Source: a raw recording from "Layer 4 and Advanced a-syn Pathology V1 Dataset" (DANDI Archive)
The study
Alpha-synuclein preformed fibrils, which seed Lewy-like aggregates, were injected into mouse primary visual cortex (V1), and neuronal calcium was imaged there in vivo, in layer 4 at 3-6 months after injection and, in another mouse line, at an advanced stage.

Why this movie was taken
It is one of many runs collected to follow activity over months; nobody chose it for what it shows. It is a spontaneous activity run in live Scnn1a-Cre:GCaMP8s mouse 1271, 4 months after injection; the file does not say whether this mouse got fibrils or was a control. Two-photon imaging of GCaMP8s, a calcium indicator mainly in layer 4 excitatory neurons, brighter when they fire; it does not label aggregates. Left: fluorescence, fixed contrast. Right: same field, dF/F above each pixel's 30th percentile, 0% black to +87% white; fine speckle is noise and embossed edges are motion. Raw rate 10 Hz, 4 frames averaged, so 0.4 s per frame; 150 frames, 0 to 59.6 s, an excerpt of a 3000-frame run. Frames were rigidly aligned (largest shift 3 px) and smoothed; bleaching was not corrected. Scale not recorded; the picture may be rotated or mirrored.

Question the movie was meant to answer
Without a described visual stimulus, which cells in this field change in brightness, when, how strongly, and are any changes shared between cells?

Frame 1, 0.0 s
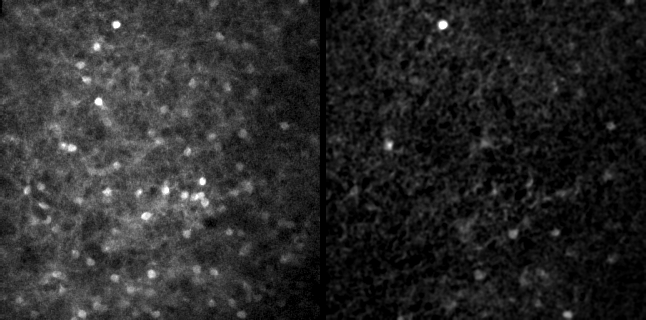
This field is a layer of excitatory neurons in living mouse V1, mostly layer 4 cells, which normally receive visual input from the thalamus and excite one another and the layers above. When such a neuron spikes, calcium enters through voltage-gated channels and binds GCaMP8s. Fluorescence rises quickly, then decays as calcium is pumped out, so each transient is a slowed trace of a spike or burst. With no described stimulus, the run probes ongoing activity driven by recurrent circuitry, residual thalamic input and behavioural state. Alpha-synuclein seeding might alter that activity, but this mouse's treatment is unknown and aggregates are unlabelled.

At this moment activity is sparse. Dozens of somata are visible over a haze of out-of-focus cells and neuropil, yet only one, near an edge of the field, is strongly above its own baseline, at the top of the dF/F scale. One member of a close pair is moderately raised while its neighbour is not, and a few scattered cells are weakly raised. Several of the brightest somata show almost no dF/F, so their brightness probably reflects high indicator expression or steadily raised calcium rather than a current transient. A single frame cannot say whether the active cells are rising or decaying, or share a drive.

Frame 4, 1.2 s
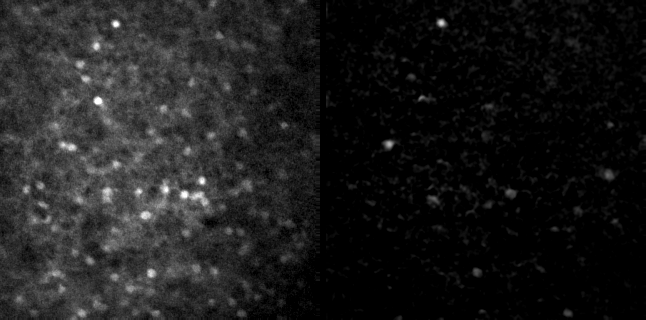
A small set of neurons is active together for about a second, with slightly different peak times, and then falls quiet. The strongest cell at the start stays high through 0.4 s, then fades but remains above baseline at 1.2 s, as expected if its firing has slowed and calcium is being cleared faster than it enters. The active member of the close pair instead climbs to about 0.4-0.8 s before easing, while its neighbour stays quiet. Of two cells near the far side of the field, one peaks at 0.4 s and fades, and the other peaks at 0.8 s. A soma in the bright central cluster rises at 0.8 s and is already easing at 1.2 s, a filled-cell signal more convincing than the motion edges around it. Of two weakly raised cells below that cluster, one falls steadily and the other peaks at 0.8 s before falling.

These peaks lie within 0.8 s of each other, so they neither prove separate inputs nor a shared one; the silent member of the pair shows that any common drive is selective. The diffuse background also drops field-wide by 1.2 s along with several of these cells, perhaps from quieter neuropil, but a small focus shift could do the same.

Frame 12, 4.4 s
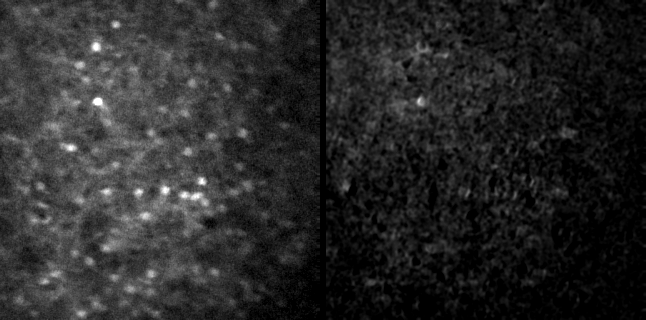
Activity passes to another neuron while the earlier transients die away. The raised member of the close pair fades until it is near baseline by 2.8 s, and the first strong cell and the central-cluster soma also decline, consistent with calcium clearance after firing stops. Meanwhile the brightest soma in the upper part of the field climbs from weakly raised at 1.6 s to the top of the dF/F scale by 2.8 s, stays there at 3.2 s and is still high at 4.0 s. GCaMP8s responds faster than that climb, so the neuron probably fired a train of spikes. Its high resting brightness therefore did not mean it was silent.

A distant cell on the far side rises weakly at about 2.8-4.0 s, overlapping this transient, but one overlap is poor evidence of shared drive.

By 4.4 s the tissue has moved: somata smear, some dim, and embossed edges appear. The strong cell's abrupt dF/F drop and the diffuse background rise therefore cannot be read purely as neural changes.

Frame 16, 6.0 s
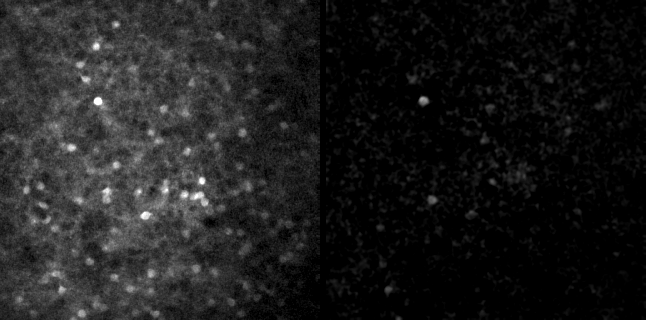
The upper neuron that became active earlier has not returned to rest. After falling from the top of the dF/F scale, its GCaMP8s signal holds at roughly +40-50% from 4.4 to 6.0 s, while the surrounding neuropil darkens over the last 0.8 s. A single burst should mostly decay over this time, so the cell probably kept spiking or fired again. Because it stays a filled soma at a steady level while its surroundings dim, local firing explains it better than a background change.

A few other somata brighten: weakly in one left of the central cluster from about 5.2 s, and more clearly in another nearer its middle, which reaches about +50% at 5.6 s and fades by 6.0 s. They could be small transients, but the tissue has probably moved. From 4.4-4.8 s some faint somata appear while some bright ones dim, and dark patches adjoin raised cells. Their overlap is therefore weak evidence of shared drive. The field-wide haze clears by 6.0 s, consistent with settling tissue, quieter neuropil or both.

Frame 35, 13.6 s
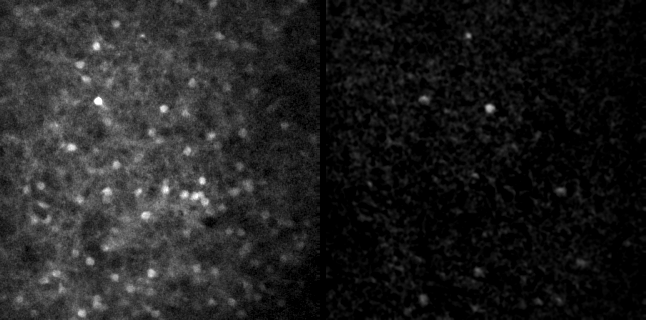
Strong activity moves between small sets of neurons. The upper neuron falls close to baseline by 7.2 s, ending its prolonged firing, and rises again only to about +30% from 12.8 s. At 6.8 s two somata at the lower edge fire almost together, one to about +64% and one to about +40-46%, and both fade by 8 s. A cell above and to the right of the central cluster then climbs to a peak near 8.8 s, at the top of the dF/F scale, and decays to near baseline by 13.6 s. As it fades, a second neuron above it rises from 9.6 s to a maximum near 12.4-12.8 s and remains raised. Such a slow, stepped climb probably reflects continued spiking, as GCaMP8s would show a single burst faster.

Some overlap now looks more suggestive of shared input. An immediate neighbour of the climbing cell is raised to about +40% at 11.2-12.0 s, and several lower somata reach +40-50% around 10.4-11.2 s, so that about eight cells are raised together at 11.2 s before easing. At least one forms a ring, as expected if cytosolic GCaMP8s is excluded from the nucleus. Surrounding neuropil is also raised then, mainly in the lower half, so common synaptic drive is plausible, but a depth shift could contribute.

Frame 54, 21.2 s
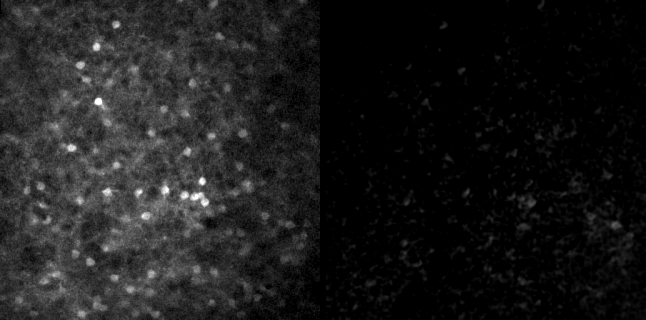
Two neurons that were recently active keep firing, others join briefly, and the field then goes quiet. The neuron that was high at 13.6 s is brighter at 14.8 s, still raised at 16.0 s and near baseline by 17.6 s, a long active period that suggests sustained spiking. The cell just above the central cluster that had peaked near 8.8 s fires again, reaching about +58% at 15.6 s and then holding near +25% through 18.8 s. A distant soma in the lower corner overlaps both, with peaks at 16.0 and 17.2 s before it fades.

At 17.2-17.6 s an upper soma brightens briefly along with a thin process, perhaps its dendrite carrying calcium. Other fine processes and weak somata appear too, so a small depth shift could also have brought them into focus.

A central-cluster neuron is strongly raised at 20.0 s and nearly back by 21.2 s, consistent with a short burst, although its uneven bright rim suggests motion adds to the signal. The neuropil haze rises and falls with it. By 21.2 s no cell stands clearly above its surroundings. Quieter shared input or settling tissue could explain that drop, but the staggered somatic peaks still argue against a common event.

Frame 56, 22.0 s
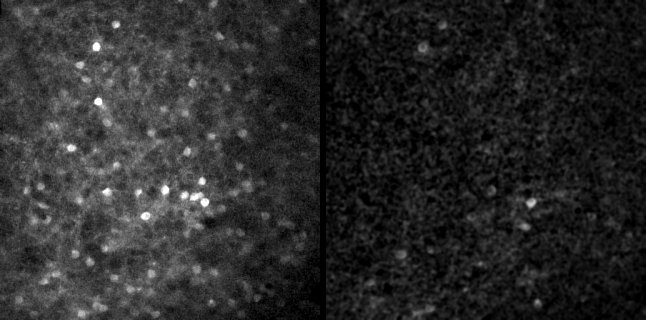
The quiet spell ends as one neuron fires again and many others brighten slightly with it. The lower-right member of the central cluster, the same cell that burst at 20.0 s, climbs from about +22% at 21.2 s through 21.6 s to a clear, filled-soma signal near +60% at 22.0 s. Calcium is still entering it faster than it is cleared, so it has probably fired a second burst or a short train within two seconds of the first.

Weaker rises appear by 22.0 s in a soma just below it, a bright upper soma and its neighbour, another cluster cell and a few lower cells. The upper soma and the other cluster cell form rings, consistent with cytosolic GCaMP8s.

The neuropil also rises across the field over the same 0.8 s. This is a better candidate for shared input than the earlier staggered peaks, perhaps recurrent or state-related. About nine in ten somata brighten slightly and almost none dims, whereas a change of focal plane should bring some cells into view and lose others, so shared neuropil calcium, which also leaks into each soma's signal, fits better than a depth shift. The strong cluster cell stands well above it.

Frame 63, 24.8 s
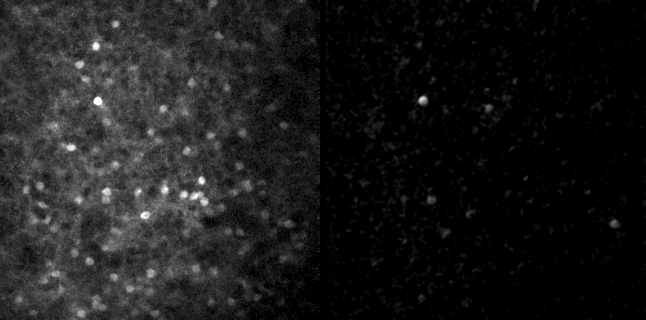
The shared rise peaks, collapses and gives way to separate firing in widely spaced neurons. The cluster neuron's GCaMP8s signal fades from 22.4 s and is only slightly above the haze by 23.2 s, as expected when a burst ends and calcium is cleared. Two adjacent lower-edge somata instead peak at 22.4-22.8 s, near +50%, as the neuropil itself reaches its maximum, and then fade with it by 24.0 s. The haze outlasts the cluster burst, so that one cell probably did not produce it. It then drops steeply to 24.8 s, through quieter input, a change of focus or both.

As it drops, the bright soma below the ring-shaped upper cell, the neuron that fired from 2 to 6 s, rises strongly at 24.4 s and stays high, while a distant soma near the far edge peaks at 24.4 s and begins to ease. A third, weaker soma, the one that was active at 10-16 s, rises alongside them. Their near-coincidence could reflect shared input. Most other somata lose brightness over these frames, so the strong upper signal, opposing the falling background, best fits local firing.

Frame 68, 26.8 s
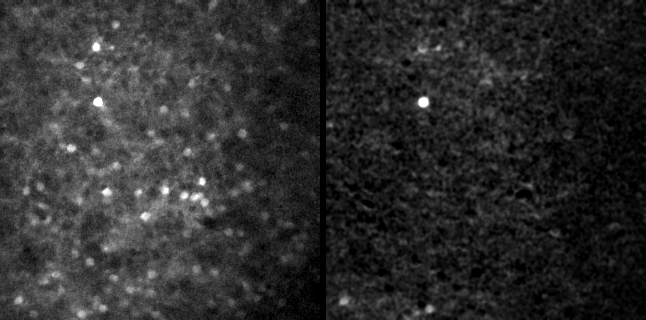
The upper neuron that began firing near 24.4 s fires again, and harder. Its GCaMP8s signal holds near +55-60% at 25.2-25.6 s, jumps to the top of the dF/F scale by 26.0 s and stays there through 26.8 s. Calcium influx and clearance were roughly balanced when a second burst or train brought in more. Its former companions diverge: the distant soma near the far edge keeps fading and is weak by 25.6 s, while the weaker soma beside the upper neuron holds near +25% and rises briefly to about +40% at 26.0 s, in step with the jump. A shared input to those two neighbours is therefore possible, but not one that also holds the distant cell.

The neuropil also brightens across the field with that jump and rises further by 26.8 s. A broad input to the local network, perhaps a change in behavioural state, could cause both, yet few somata respond. The two lower-edge cells that fired together at 6.8 s are both clearly raised again at 26.8 s, which hints that they share an input. Crescent-shaped edges elsewhere, including at the ring-shaped upper cell, point to tissue movement, so these late changes are less secure.

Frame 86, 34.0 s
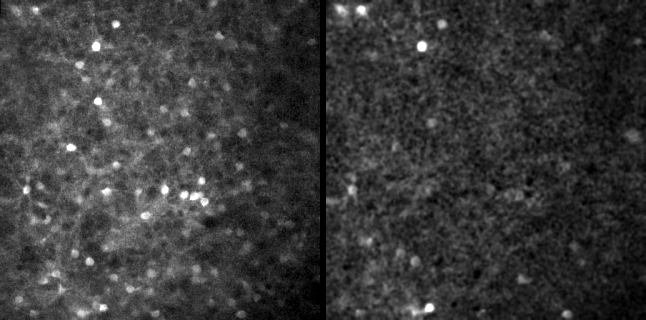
Firing passes from one upper neuron to the neighbour above it, and then many cells become active together. The lower cell holds its maximum through 28.0-28.4 s, then falls to about half by 29.2 s and is weak by 31.6 s, as calcium clears after its second burst. The previously ring-shaped upper cell is already near the top of the scale by 28.4 s as a filled soma, so the two overlap briefly; it dips around 29.2 s, holds the maximum from 30.0 to 31.6 s, falls to about half at 32.8 s and is back by 33.6 s, indicating renewed spiking.

At 30.8-31.2 s about ten widely spaced neurons are raised together as the neuropil brightens: a central-cluster cell jumps to about +77% and several cells near the lower edge, lower right and left edge reach +50-60%. A second, larger rise follows, with two adjacent neurons in the near upper corner, a lower-edge cell and the topmost soma climbing from 32.8-33.6 s and the neuropil reaching its highest level, about 18% above baseline, at 34.0 s.

Two group rises with the haze, each in a partly different set of cells, are the best evidence so far for shared input to the network. Motion at 29.2 s makes the weak somata seen there less secure.

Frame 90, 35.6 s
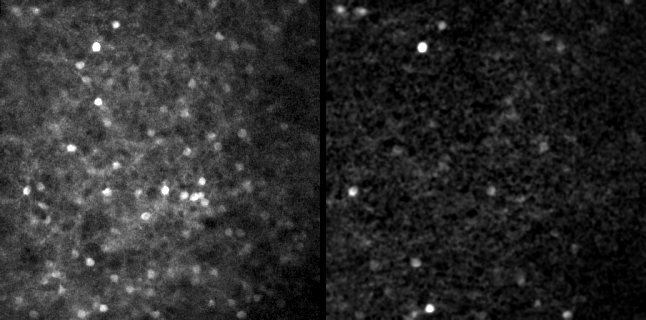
The shared rise reaches its widest extent and then breaks up. At 34.4 s about fifteen neurons stand clearly above their surroundings, more than at any other time so far; by 35.6 s most are fading. The strong upper neuron stays at the top of the dF/F scale throughout, so it has probably kept spiking, although saturation hides any dips. The lower-edge cell also stays high, the topmost soma is raised to about +60-70% through 35.2 s, and the two corner neurons hold until 35.2 s; these last three then fall together. The corner somata look flattened at 35.6 s, so slight movement may add to calcium clearance there.

Weaker cells join and leave at different times: a soma below the upper pair peaks at 34.4 s and fades, and one at the left of the central cluster is clear from 34.4 s, then eases by 35.6 s. The neuron near the left edge keeps its signal and looks like a compact soma, although the fine processes around it at 34.0-34.4 s, probably dendrites, disappear.

Neuropil declines, most sharply by 35.6 s. Waning common input fits both the haze and the many falling somata, while the few that persist show cell-specific firing outlasting the shared drive.

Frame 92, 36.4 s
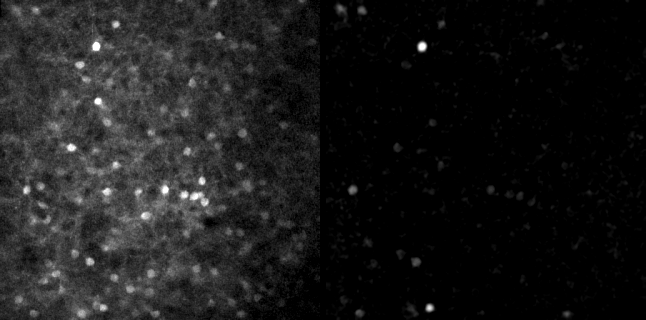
The network's common signal finishes collapsing, while a few neurons outlast it. Neuropil fluorescence falls at both steps and is at or below baseline almost everywhere by 36.4 s, so the haze that accompanied the shared rise near 34 s is gone. The strong upper neuron nevertheless stays at the top of the dF/F scale, which points to continued spiking rather than borrowed background. The lower-edge cell also remains strongly raised, but it comes off the top of the scale to about +64%, a larger fall than the haze alone should give, so its firing has probably slowed.

The neuron near the left edge dims steadily to about half its earlier level, the two corner neurons and the topmost soma weaken, and so does the soma left of the central cluster, as expected if their firing has slowed and calcium is being cleared. Part of each drop is lost haze.

Several weak somata, including two in the central cluster, look more distinct by 36.4 s, but none of them brightens: nearly every soma in the field loses signal, and these are simply uncovered as the haze drops away. They are not new firing, and the near-universal fall fits a loss of common neuropil input better than a change of focal plane.

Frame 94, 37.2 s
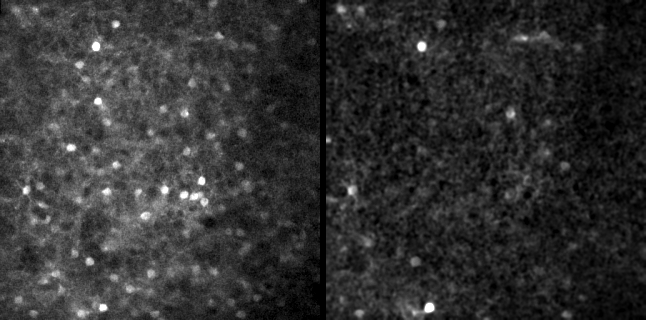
The common background signal returns within 0.8 s of its collapse, and most active neurons recover with it. Neuropil brightens across the field through 36.8 and 37.2 s. The upper neuron stays pinned at the top of the dF/F scale, so it probably keeps spiking, although saturation would hide a swing. The lower-edge cell, which had dropped with the haze, climbs back to the top by 37.2 s, a larger change than the haze itself, so this neuron probably shares part of the drive.

The neuron near the left edge strengthens again by 37.2 s as fine processes reappear around it. Soma, processes and haze fell together and now return together, as expected if renewed firing carries calcium into its dendrites alongside a common input. Almost every soma brightens a little and none clearly dims, which argues against a shifting focal plane, since that should lose some cells as it gains others.

A soma above the central cluster rises to nearly +60% at 37.2 s, as does a long process near the upper edge, perhaps a dendrite. Another soma, in the left half of the field, peaks at 36.8 s and eases, perhaps a short burst. The responses differ in timing, but most follow the haze, so a shared event is now the more likely reading.

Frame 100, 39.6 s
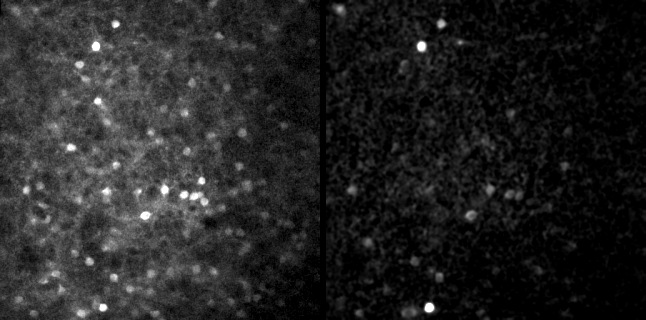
A group of neurons peaks together, and then firing thins to a few cells near the central cluster. At 37.6 s about fourteen neurons are raised as the neuropil holds its high level: the cell above the central cluster, another to its right, two cluster cells and a lower-left soma all reach about +50-65%. The left-edge neuron peaks slightly later, around 38.0 s, with bright processes radiating from it, probably dendrites. At 38.4 s the neuropil drops and those processes vanish, yet the soma stays bright before decaying through 39.6 s, so its spiking outlasts the common signal.

As it decays, a lower soma peaks at 38.8 s and fades, a ring-shaped soma just below the central cluster rises at 38.8 s and stays raised, and a cluster neighbour peaks at 39.2 s. These staggered, modest rises look like separate short bursts, perhaps with some common input.

The strong upper neuron dips at 38.8 s and recovers to maximum, suggesting a brief slowing and renewed firing, and the topmost soma above it is also raised, to about +60% at 38.0 and 39.6 s. The lower-edge cell stays high even as neuropil falls again at 39.6 s, so its signal is not haze.

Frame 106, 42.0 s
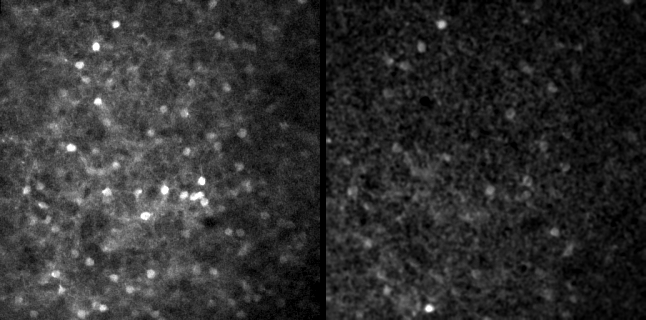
The upper neuron's long active period ends while the lower-edge cell keeps going. From 40.0 s the upper cell's GCaMP8s signal falls in steps to only weakly raised at 42.0 s; such a gradual fall probably reflects slowing firing as well as calcium clearance. The soma above it instead strengthens from 41.2 s, so these neighbours are not simply following one input. The ring-shaped cell below the cluster and its cluster neighbours also fade by about 40.4 s.

A lower-left soma then peaks at 41.2 s with a halo of neuropil or processes, and subsides, suggesting a short burst.

Neuropil reaches its minimum near 40.4 s, recovers first in the lower half, and is raised across the field by 42.0 s. Spreading network input could do this, but so could a tilted depth shift. Weak somata and fine processes emerge with it, while one bright upper soma stays at baseline, so shared firing remains unproven.

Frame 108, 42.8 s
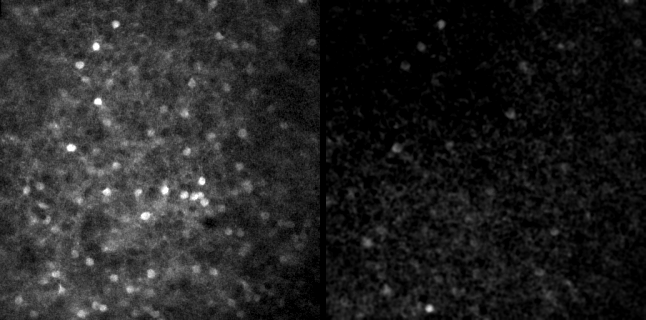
The field-wide rise proves brief. Neuropil falls within 0.8 s, collapsing almost completely in the upper left while staying weakly raised in the lower half, which had also brightened first. A simple travelling wave of input should fade first where it began, so a stronger response in the lower half or a tilted depth shift fits better. The fine processes left of centre vanish and several weak somata, including a cluster neighbour, fade with the haze, so their shared rise remains poor evidence of common firing.

The lower-edge neuron stays strongly raised throughout, so it is probably still spiking. The soma above the formerly strong upper cell eases to moderately raised, while that cell stays weakly raised; the pair's calcium is probably clearing as firing slows, although lost haze contributes.

A bright left soma disappears from dF/F at 42.4 s and returns, unevenly lit, at 42.8 s, so movement is as likely as a new burst.

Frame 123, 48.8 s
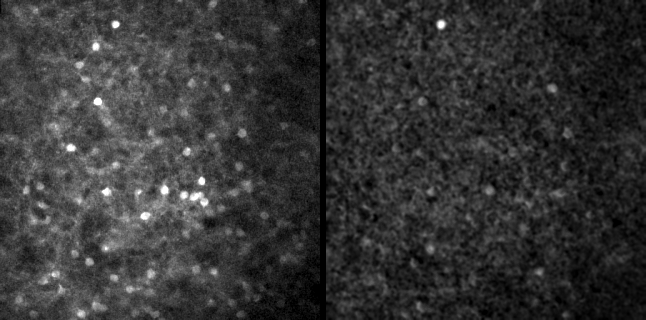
Sustained firing passes from the lower-edge cell to the topmost bright soma, just above the formerly strong upper neuron. The lower-edge cell's GCaMP8s signal is weak by 44.0 s and near the level of the haze by 48.8 s, ending a period that had outlasted several swings in that haze. The topmost soma first fades too, almost to baseline at 44.8 s, then rises from 45.6 s, reaches the top of the dF/F scale by 46.4 s and stays at or near it, with a slight dip at 48.4 s. More than two seconds at this level suggests repeated spiking, though saturation hides small dips. Its neighbour below stays near baseline, so the pair again does not simply share one drive.

Neuropil almost vanishes at 44.0 s, rises at 45.6 s, falls at 46.8 s and is raised field-wide by 48.8 s, without matching the top neuron. A lower-right soma jumps to about +50% at 46.4 s, holds near +40% for another 1.2 s and then eases, probably a burst followed by continued spikes. At 48.8 s most somata brighten slightly with the haze, and the only clear losers are cells whose own transients are ending, so the rise fits shared neuropil input better than a change of focal plane. Weak somata seen within it are still poor evidence of individual firing.

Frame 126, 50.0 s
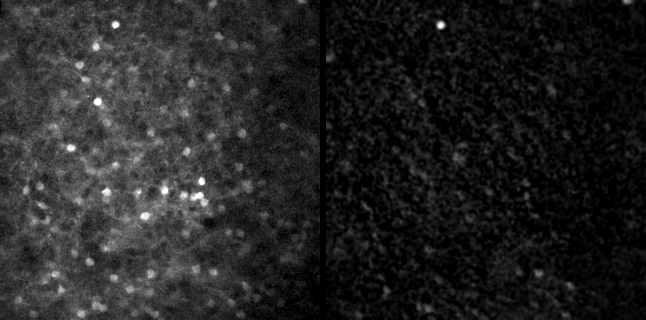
The shared background signal collapses again while the topmost bright soma keeps its calcium high. Neuropil is still raised at 49.2 s, dims at 49.6 s and is close to baseline by 50.0 s. The topmost soma nevertheless stays at or near the top of the dF/F scale, so it has probably kept spiking for nearly four seconds, and haze cannot account for its signal.

The weaker cells do not move as a group. A soma in the upper part of the far side peaks at 49.2 s and fades steadily, as expected after a short burst. Two central-cluster cells follow one another: the upper member is clearest at 49.2 s and the one below it at 49.6 s, and both are weak by 50.0 s. A soma at the upper far corner appears at 49.2 s and is still raised at 50.0 s against the falling haze, suggesting firing, although it lies at the edge of the field where movement can alter its signal. A left-side bright soma stands out only at 49.2 s, when fine processes also appear, so a slight depth shift is as likely there as firing. Nearly all other somata fall with the haze, which fits quieter common input.

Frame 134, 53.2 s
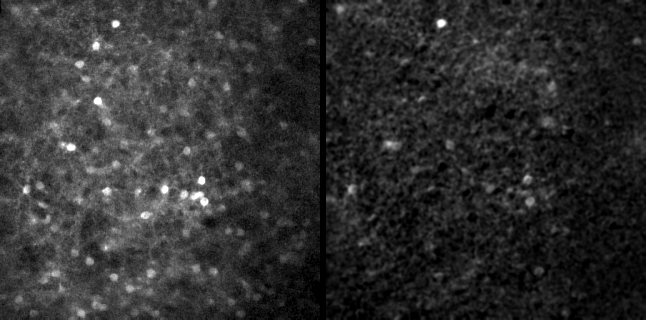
The topmost bright soma slows and then resumes strong firing as other small sets of neurons rise. Its GCaMP8s signal falls to about half scale at 50.8-51.2 s, recovers from 51.6 s and is back at the top of the dF/F scale by 52.4-52.8 s, within an active period now over six seconds long.

Similarly oriented crescents mark tissue movement at 51.2 s, when neuropil is low, so that dip is not purely neural. A soma at the left of the central cluster is then raised at 51.6-52.0 s, to about +60%, and fades by 52.8 s, probably a short burst, although its lopsided signal suggests motion contributes. The two adjacent neurons in the near upper corner, which had been active together from 33 to 35 s, brighten together again at 52.0-52.4 s. This repeated pairing is better evidence of a shared input than a single overlap. The cluster's lower-right cell changes from a partial edge to a filled soma by 52.8 s.

At 53.2 s the left-edge neuron, an upper cluster cell and the once-active member of the close pair, beside its bright left-side neighbour, rise with the haze. Common input is plausible, but the tissue also moves in this frame, so movement probably contributes.

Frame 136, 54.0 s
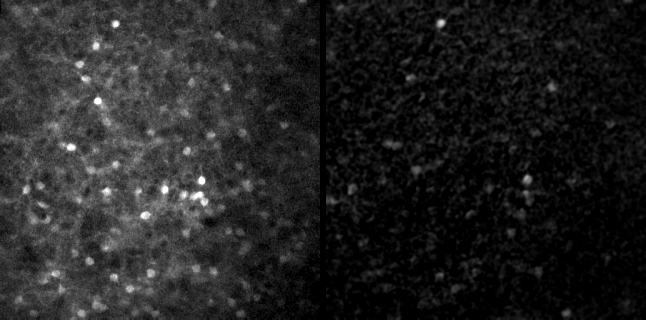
The small group rise breaks apart within 0.8 s, with one central-cluster neuron outlasting it. As neuropil dims slightly by 53.6 s and then collapses by 54.0 s, the upper cluster cell's GCaMP8s signal strengthens at 53.6 s and stays a compact, filled soma, so it has probably fired further spikes. The cluster's lower-right cell instead fades from its 53.2 s level, as expected after a short burst, while the left-edge neuron and the member of the close pair also weaken. Their diverging courses argue against a lasting common drive, though lost haze adds to the declines.

The topmost soma falls from near the top of the scale to about +63% by 54.0 s, probably because its firing is slowing.

A soma among the bright upper-left cells goes from faint to about +30% between 53.6 and 54.0 s. GCaMP8s could report a new burst that fast. It is the only cell to rise clearly while most somata fall, so a field-wide change of focus does not explain it well, though local movement could still add to so brief a signal.

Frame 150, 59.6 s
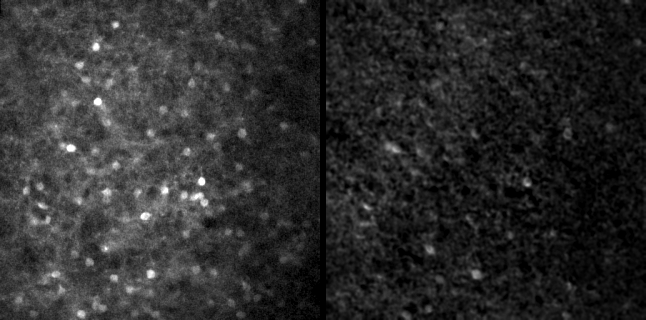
The topmost soma's long active period ends, the network goes quiet, and a lower neuron fires. The topmost cell's GCaMP8s signal drops to about +30% by 54.8 s and lower by 56.4 s, recovers partly to nearly +50% at 56.8 s and is only weakly raised by 59.6 s. Calcium is being cleared as firing stops, with perhaps one last short burst. The upper cluster neuron falls close to baseline by 54.8-55.2 s, returns to about +30% at 56.0-56.4 s and later fades to a thin rim. At 54.4 s a soma in the upper-left group flashes to about +44% in a single frame, probably a brief burst.

Neuropil is almost absent at 54.8 s, returns first in the upper half by 56.8 s and spreads across the field by 59.6 s. The 42 s rise began in the lower half, so these swings have no fixed origin; input or a tilted depth shift could explain both.

A bright lower soma, near baseline until 58.4 s, is strongly raised at 58.8-59.2 s and eases by 59.6 s, best explained by a burst. The bright left-side neuron and its pair partner strengthen alongside it, but their signal becomes lopsided, so movement probably contributes. Shared drive between these cells remains plausible but unproven as the excerpt ends.

